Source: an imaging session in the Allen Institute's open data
# Interneurons in the visual cortex of an impatient mouse report the image, not the mistake

This mouse was supposed to wait until a picture changed and then lick for water. It rarely waited. Of 1,223 trials in an hour, 1,128 ended in a premature lick, and because each such lick postponed the next change, the same picture kept coming back: typically about 40 times in a row, and once 385 times, for nearly five minutes.

That impatience makes two questions unusually easy to ask. When the mouse licks at nothing, has its visual cortex signalled a change that never happened? And what becomes of cortical inhibition when one image repeats for minutes? Here the inhibitory neurons of primary visual cortex gave a large, brief signal at real changes and almost none before false licks. Between changes their calcium settled into a pattern specific to the current image, which each flash topped up and which hardly weakened over minutes.

## The cells and the task

Inhibitory interneurons control when and how strongly the excitatory cells of cortex fire. From other work, parvalbumin cells inhibit mainly cell bodies, somatostatin cells inhibit dendrites, and VIP cells inhibit other interneurons. In layer 1, just under the surface, further types inhibit the dendritic tufts where feedback from other areas arrives. In this male mouse, nearly four months old, the calcium indicator jGCaMP8s was targeted to all of these classes together, so no cell can be assigned a type.

The account rests on 471 cell bodies in eight planes of one column, 400 µm wide and 40 to 308 µm deep, each imaged about 11 times a second. The top two planes lie nominally in layer 1 and the rest mostly in layer 2/3. Activity is given in SD, the standard deviation of each cell's own fluorescence over the session. A "response" is the rise 60–200 ms after an image appears, before most licks.

The mouse stood on a running disc and watched one of eight natural scenes flash for 250 ms, with 500 ms of grey between flashes. This is the first stage of the standard curriculum to use natural images. There were 83 changes: 68 hits, 10 misses and five with free water. The mouse did notice them. It licked after 87% of changes, against 36% of repeats that followed a similar wait of three seconds or more. No pupil or eye record was available.

## 1. False licks come without a false change signal

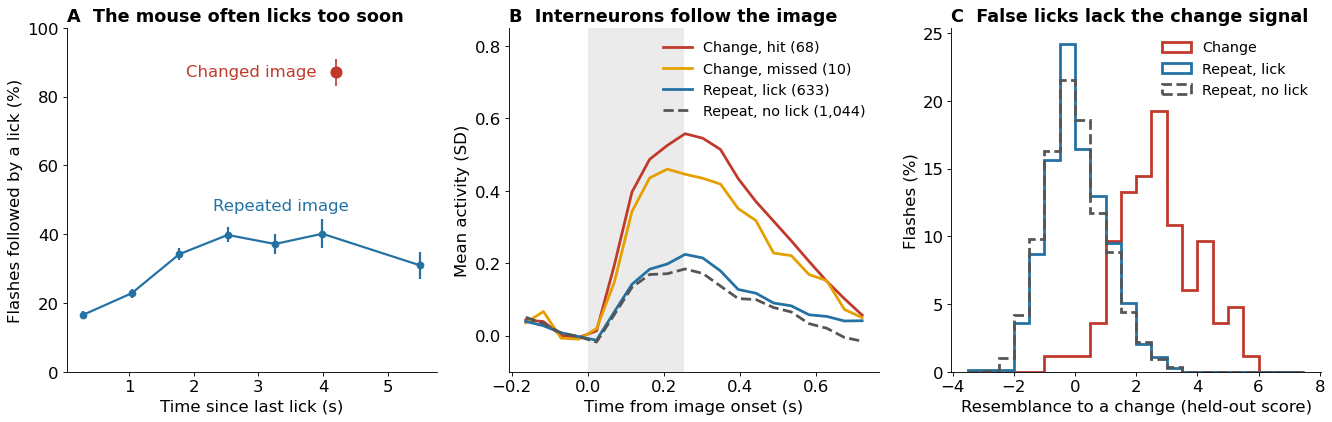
An ordinary repeated flash excited 350 of the 471 cells, with strong responders reaching half their peak in about 100 ms. A changed image drove the population 2.7 times as hard as repeats of that same image at a similar running speed. In the median cell, fluorescence rose 6.6% for a change and 2.3% for a repeat. The extra response was significant in 258 cells, or about 150 after the strictest subtraction of the background glow from surrounding axons and dendrites. Just one cell significantly preferred repeats. The extra response was present in the first 100 ms, long before the tongue or the water arrived. The ratio varied from 2.2 to 3.0 with different allowances for the background and for the fading response to the previous flash.

False licks looked much like real reports. They were locked to the flashes, with a median delay of 380 ms against 350 ms for changes. The interneurons nevertheless treated those flashes as repeats. On held-out trials, the population pattern distinguished a change from a repeat with a score of 0.95, where 0.5 is chance and 1 is perfect. The same pattern distinguished 633 repeats that drew a lick from 1,044 that did not with a score of 0.52. A threshold crossed by 80% of real changes was crossed by 6% of false-lick flashes and 5% of ignored ones.

The separation was not absolute. Once image, speed and waiting time were allowed for, the population responded 0.026 SD more before a false lick, about a tenth of the 0.25 SD added by a real change. Some of that may be early movement, although a similar trace preceded the slower licks too. Activity then stayed about 0.05 SD higher for a second, which could reflect arousal or the lick itself.

Misses were the reverse case. All ten missed changes evoked more than their matched repeats, by 0.19 SD on average against 0.26 SD for hits, a difference too uncertain to rely on (p = 0.06). Five of the misses fell in one 80-second stretch of repeated sprints.

The likeliest reading is that this circuit carries the evidence and the errors arise elsewhere. The tendency to lick at a repeat grew from 17% just after a lick to about 40% some 2.5 s later, as if an urge built up and the next flash released it. That is a guess, and one small patch of cortex cannot exclude false signals in other parts of the visual field or in excitatory cells.

## 2. The change signal lasts one flash, and minutes of repetition take little more away

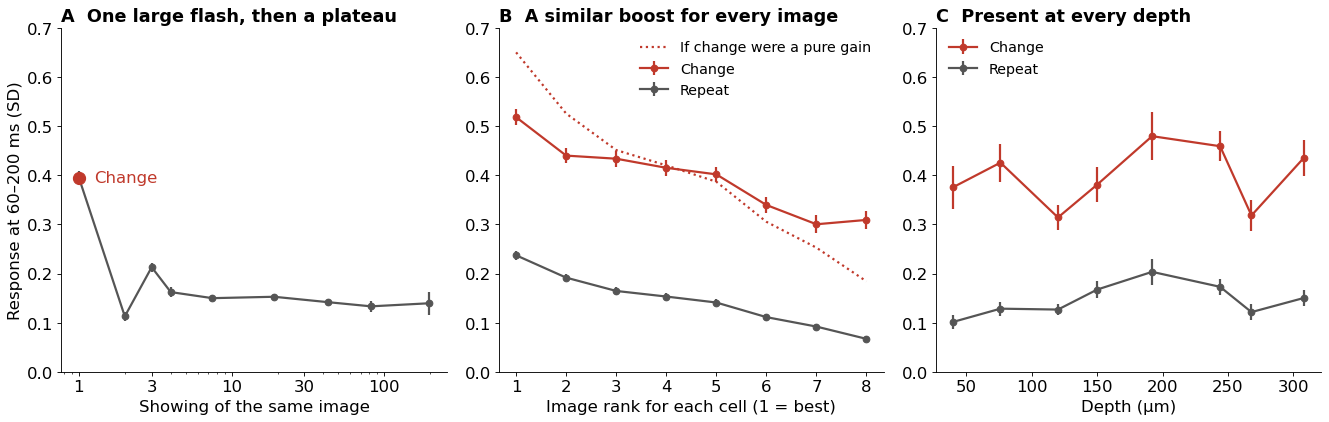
The population response was 0.40 SD on the first showing of an image, 0.11 on the second, 0.21 on the third and about 0.15 thereafter. The zigzag should not be taken literally, because the mouse was drinking and the large first response was still decaying.

The plateau is the firmer result. In the 19 runs that lasted a minute or more, responses after the sixtieth flash were 101% of those on flashes 11 to 30 (95% interval 90–114%). A long run did not make the eventual change more striking either. The size of the change signal was unrelated to whether 10 or several hundred flashes had preceded it (rank correlation 0.06), and it did not decline over the hour.

The process that discounts a repeated image therefore reaches its limit within a few seconds. Depression of excitatory synapses, which builds and recovers quickly, would behave this way. In trained mice doing this task, a model with depressing synapses explained neural responses and behaviour better than one that held the image in persistent firing (Hu et al., 2021, PLoS Computational Biology). Other work finds that some interneurons grow more responsive during sustained stimulation (Heintz et al., 2022, Nature Communications). At the moment of an image change, however, nine cells in ten here leaned towards the new image.

## 3. A change boosts even the images a cell does not prefer

If adaptation simply turned down each cell's gain, a change would multiply all its responses by the same factor. It did not. With images ranked for each cell on separate trials, the best image evoked 0.24 SD as a repeat and 0.52 as a change. The worst evoked 0.07 and 0.31. Repeat responses thus differed more than threefold while the increments, 0.28 and 0.24 SD, were similar. The worst image kept most of its boost under stricter background subtraction.

The boost was not blind to preference, though. With images ranked by the level of activity they sustained, the increments were 0.28 and 0.20 SD, and in spiking estimated from the calcium the best image gained about twice as much as the worst. Cells that responded more to repeats also gained more (correlation 0.5). A single change response still identified the new image about half the time, where chance is one in eight.

The increment was present at every depth. Its contrast with repeats was greatest near the surface: 3.7-fold at 40 µm and 3.3-fold at 76 µm, against 2.3- to 2.9-fold in the planes below. This was because the uppermost cells responded weakly to repeats; their change response was of ordinary size. Allowing for the fading response to the previous flash narrows the difference, to 2.6-fold at 40 µm against about twofold below layer 1.

Interneurons are known to pool input from many differently tuned excitatory neighbours. Any new image should recruit a fresh, unadapted set of those neighbours, so pooling could turn many image-specific signals into a broader message that something has changed. A shared input from outside the area would also fit. So would a subtler possibility, that a cell's "worst" image is partly just the one to which it adapts most.

## 4. Each image builds up its own pattern of interneuron calcium

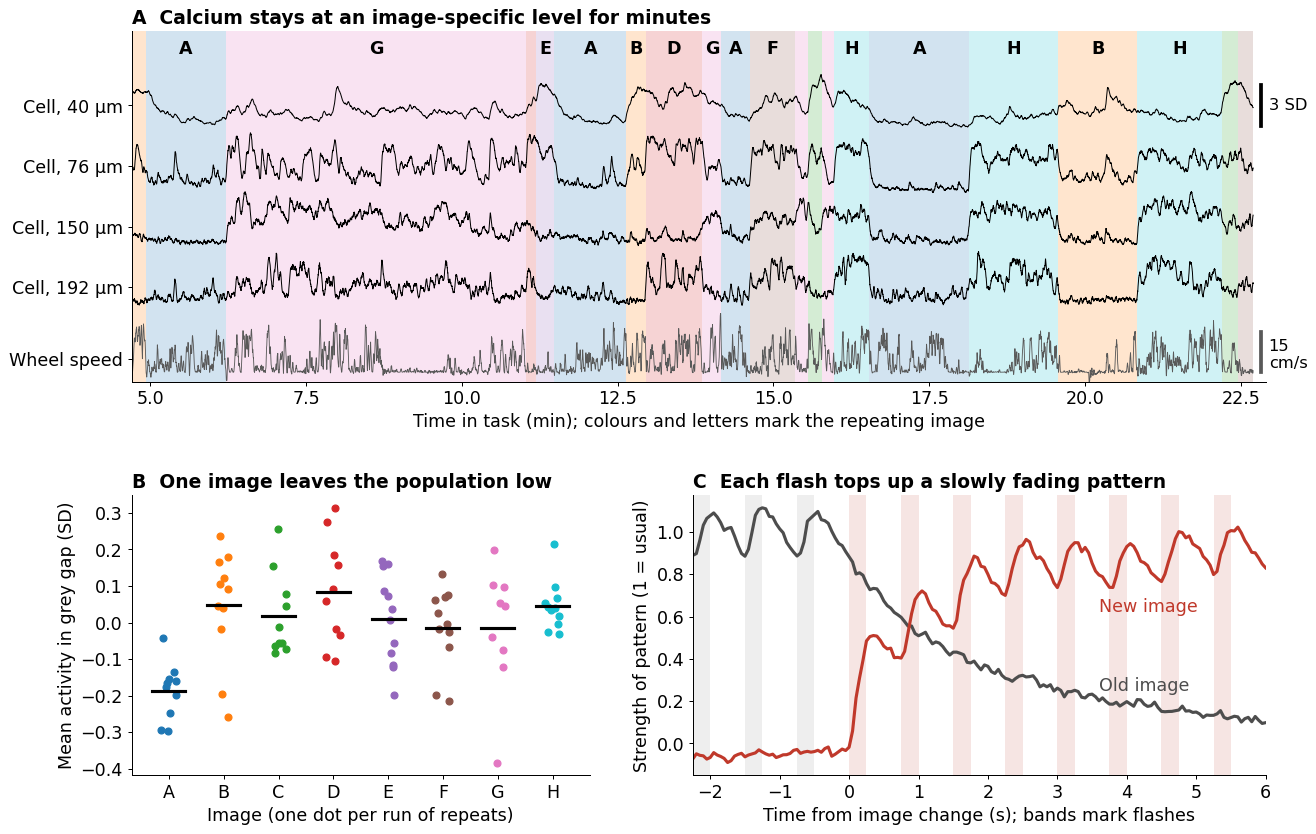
Many cells climbed or sank to a new level when the image changed and stayed near it until the next change; the figure shows four of the clearest. In the last 150 ms of the grey gap, when the screen was identical for all images, the level of 408 cells (87%) depended on which image was repeating, after allowing for running, licking and slow drift. In the median cell, the best and worst images differed by 0.57 SD on held-out runs, or about 11% in fluorescence. That is two to three times the full rise and fall produced by each flash.

A single grey gap was enough to identify the image 98% of the time in held-out runs, against 11–14% with shuffled labels. Accuracy was the same whether the mouse stood or ran, and remained 97% beyond the hundredth repeat. It was 99% just before false licks, so those errors did not follow a loss of this trace. Layer 1 was no less informative than deeper tissue: 40 cells from the top plane gave 77%, and 40 from the deepest gave 54%, although deeper signals are also dimmer.

One scene, image A in the figure, left the whole population about 0.2 SD lower than the others did. It set the lowest level for 157 of the 408 selective cells, three times an even share, although the mouse ran at a similar speed while it was showing. The overall activity of interneurons in this column depended on the picture.

The pattern changed over slowly. After one flash of a new image, the gap still looked like the old image 92% of the time. Old and new were tied after two flashes, and the new image led with 81% after three.

It would be tempting to call this a memory, but calcium and its indicator outlast spikes, and repeated bursts can add up to a plateau with no firing in between. The pattern behaved like just such a sum. It strengthened during each flash and lost nearly a fifth of its strength in each gap. After a change, the old pattern went on fading at a similar rate, halving in about 1.5 s, while the new one climbed a step with each flash. Image-specific bursts and a slow decay are enough to explain this. The session shows that interneuron calcium carries the recent image continuously, but it does not show that the cells keep firing, or inhibiting, through the gap.

## 5. A few slow steps recruit most of the population

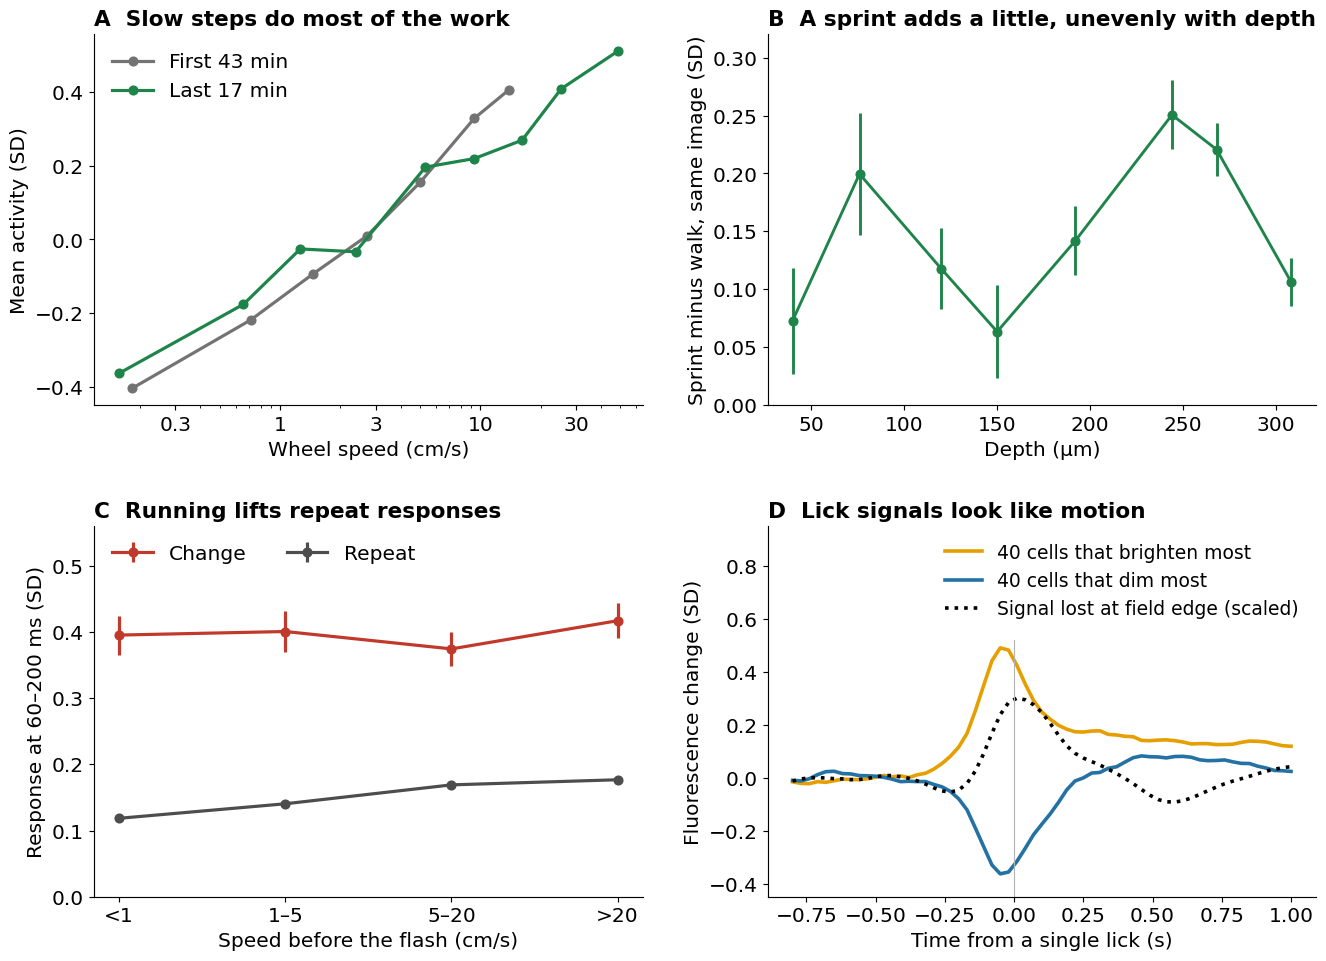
Locomotion raised activity in 440 cells (93%) and lowered it in eight. For 43 minutes the mouse alternated between standing and a halting walk, and then it began to sprint, at up to about 80 cm/s. Population activity followed the logarithm of speed (correlation 0.81) better than speed itself (0.57). In the final 17 minutes, moving at only 5 cm/s raised activity by about 0.6 SD, while ten times that speed raised it by about 0.9 SD. Nearly two thirds of the effect came with the first slow steps.

While the same image was repeating, going from a walk of 5–20 cm/s to a sprint above 30 cm/s added only 0.15 SD. The gain was smallest at 40 and 150 µm (0.07 and 0.06 SD) and largest at 76, 244 and 268 µm (0.20–0.25 SD), so it followed no simple order of layers.

Movement also enlarged the response to repeats, from 0.12 to 0.17 SD. The response to changes was 0.39 SD in both states, so a change stood out 3.3-fold at rest and 2.3-fold during movement. With only 21 changes at rest, however, a similar small boost to changes cannot be excluded.

Locomotion can explain what might otherwise pass for suppression by reward. Three to six seconds after water arrived, 285 cells were less active than before the change and only 20 were more active. But the mouse stopped to drink, slowing from 12 to 2 cm/s, and stopping predicted a fall of 0.35 SD, more than the 0.24 observed.

Such broad recruitment agrees with reports that running increases the activity of VIP, somatostatin and parvalbumin cells alike during visual stimulation (Pakan et al., 2016, eLife). The steep rise at low speed suggests a shift of brain state, perhaps carried by acetylcholine or noradrenaline. Without the pupil, arousal and movement cannot be separated.

## 6. Few cells are clearly suppressed by the images

In well-trained mice, VIP cells are suppressed by familiar images and ramp up between flashes, whereas novel images excite them (Garrett et al., 2020, eLife). A mixed population might then contain a minority whose activity drops at image onset. Here only 13 cells (3%) did so. The number is sensitive to the bright, flash-driven background: it was one with no background subtraction and 43 (9%) with full subtraction. Excitation dominated either way, with 240 cells still clearly excited under that strict treatment.

A somewhat larger group, 47 cells, dipped below baseline just after the image disappeared. They made up 18% of cells in the three deepest planes and 5% above. Their dip persisted when the mouse was still, but in most it vanished without background subtraction, and they may simply lack the response to image offset seen in the tissue around them.

Perhaps these images were not yet familiar enough to produce the suppression seen after long training, although how many days the mouse had seen them is unknown. VIP cells are themselves a minority of interneurons, so the higher count could also include a good share of them. Deciding needs the same cells on later days, with their types known.

## 7. The population gives little warning of a lick

In the half second before a flash that drew a false lick, the interneurons were 0.14 SD quieter than before an ignored flash. That looks like a permissive drop in inhibition, but the mouse was more apt to lick when standing still, and standing still quiets these cells. With speed, image, waiting time and time in the session accounted for, the difference was 0.00 ± 0.01 SD.

For licks later than 350 ms, even a readout tuned to predict the lick scored only 0.54 from the early visual response. It reached 0.68 at 200–300 ms, when the mouse was already braking.

Around the lick itself, some cells brightened by about 0.5 SD and others dimmed by about 0.35 SD, reaching half their size some 140 ms before the tongue touched the spout (panel D of the last figure). They resemble opposing groups of motor-planning neurons, but they are probably moving tissue. The two signals were near mirror images, lasted only a quarter of a second, and overlapped a loss of signal at one edge of the field. Of the 80 most affected cells, 79 lay in the four deep planes, which share one of the microscope's two beams, so that bias may be optical. A small shift of the brain as the mouse braces and licks would carry some cells into focus and others out. A real motor signal could be hidden underneath, but this session does not establish one.

## What the circuit appears to do

In this one mouse, early in learning, the interneurons of upper visual cortex combined three signals. A broad rise said that the animal was moving. A cell-specific pattern, renewed by each flash, said which picture had been showing. A brief surge, strongest for a cell's favourite images but present even for its worst, said that the picture had changed. All three were clear while the mouse was spoiling nine trials in ten. What it still had to learn was probably less how to see the change than how to wait for it.

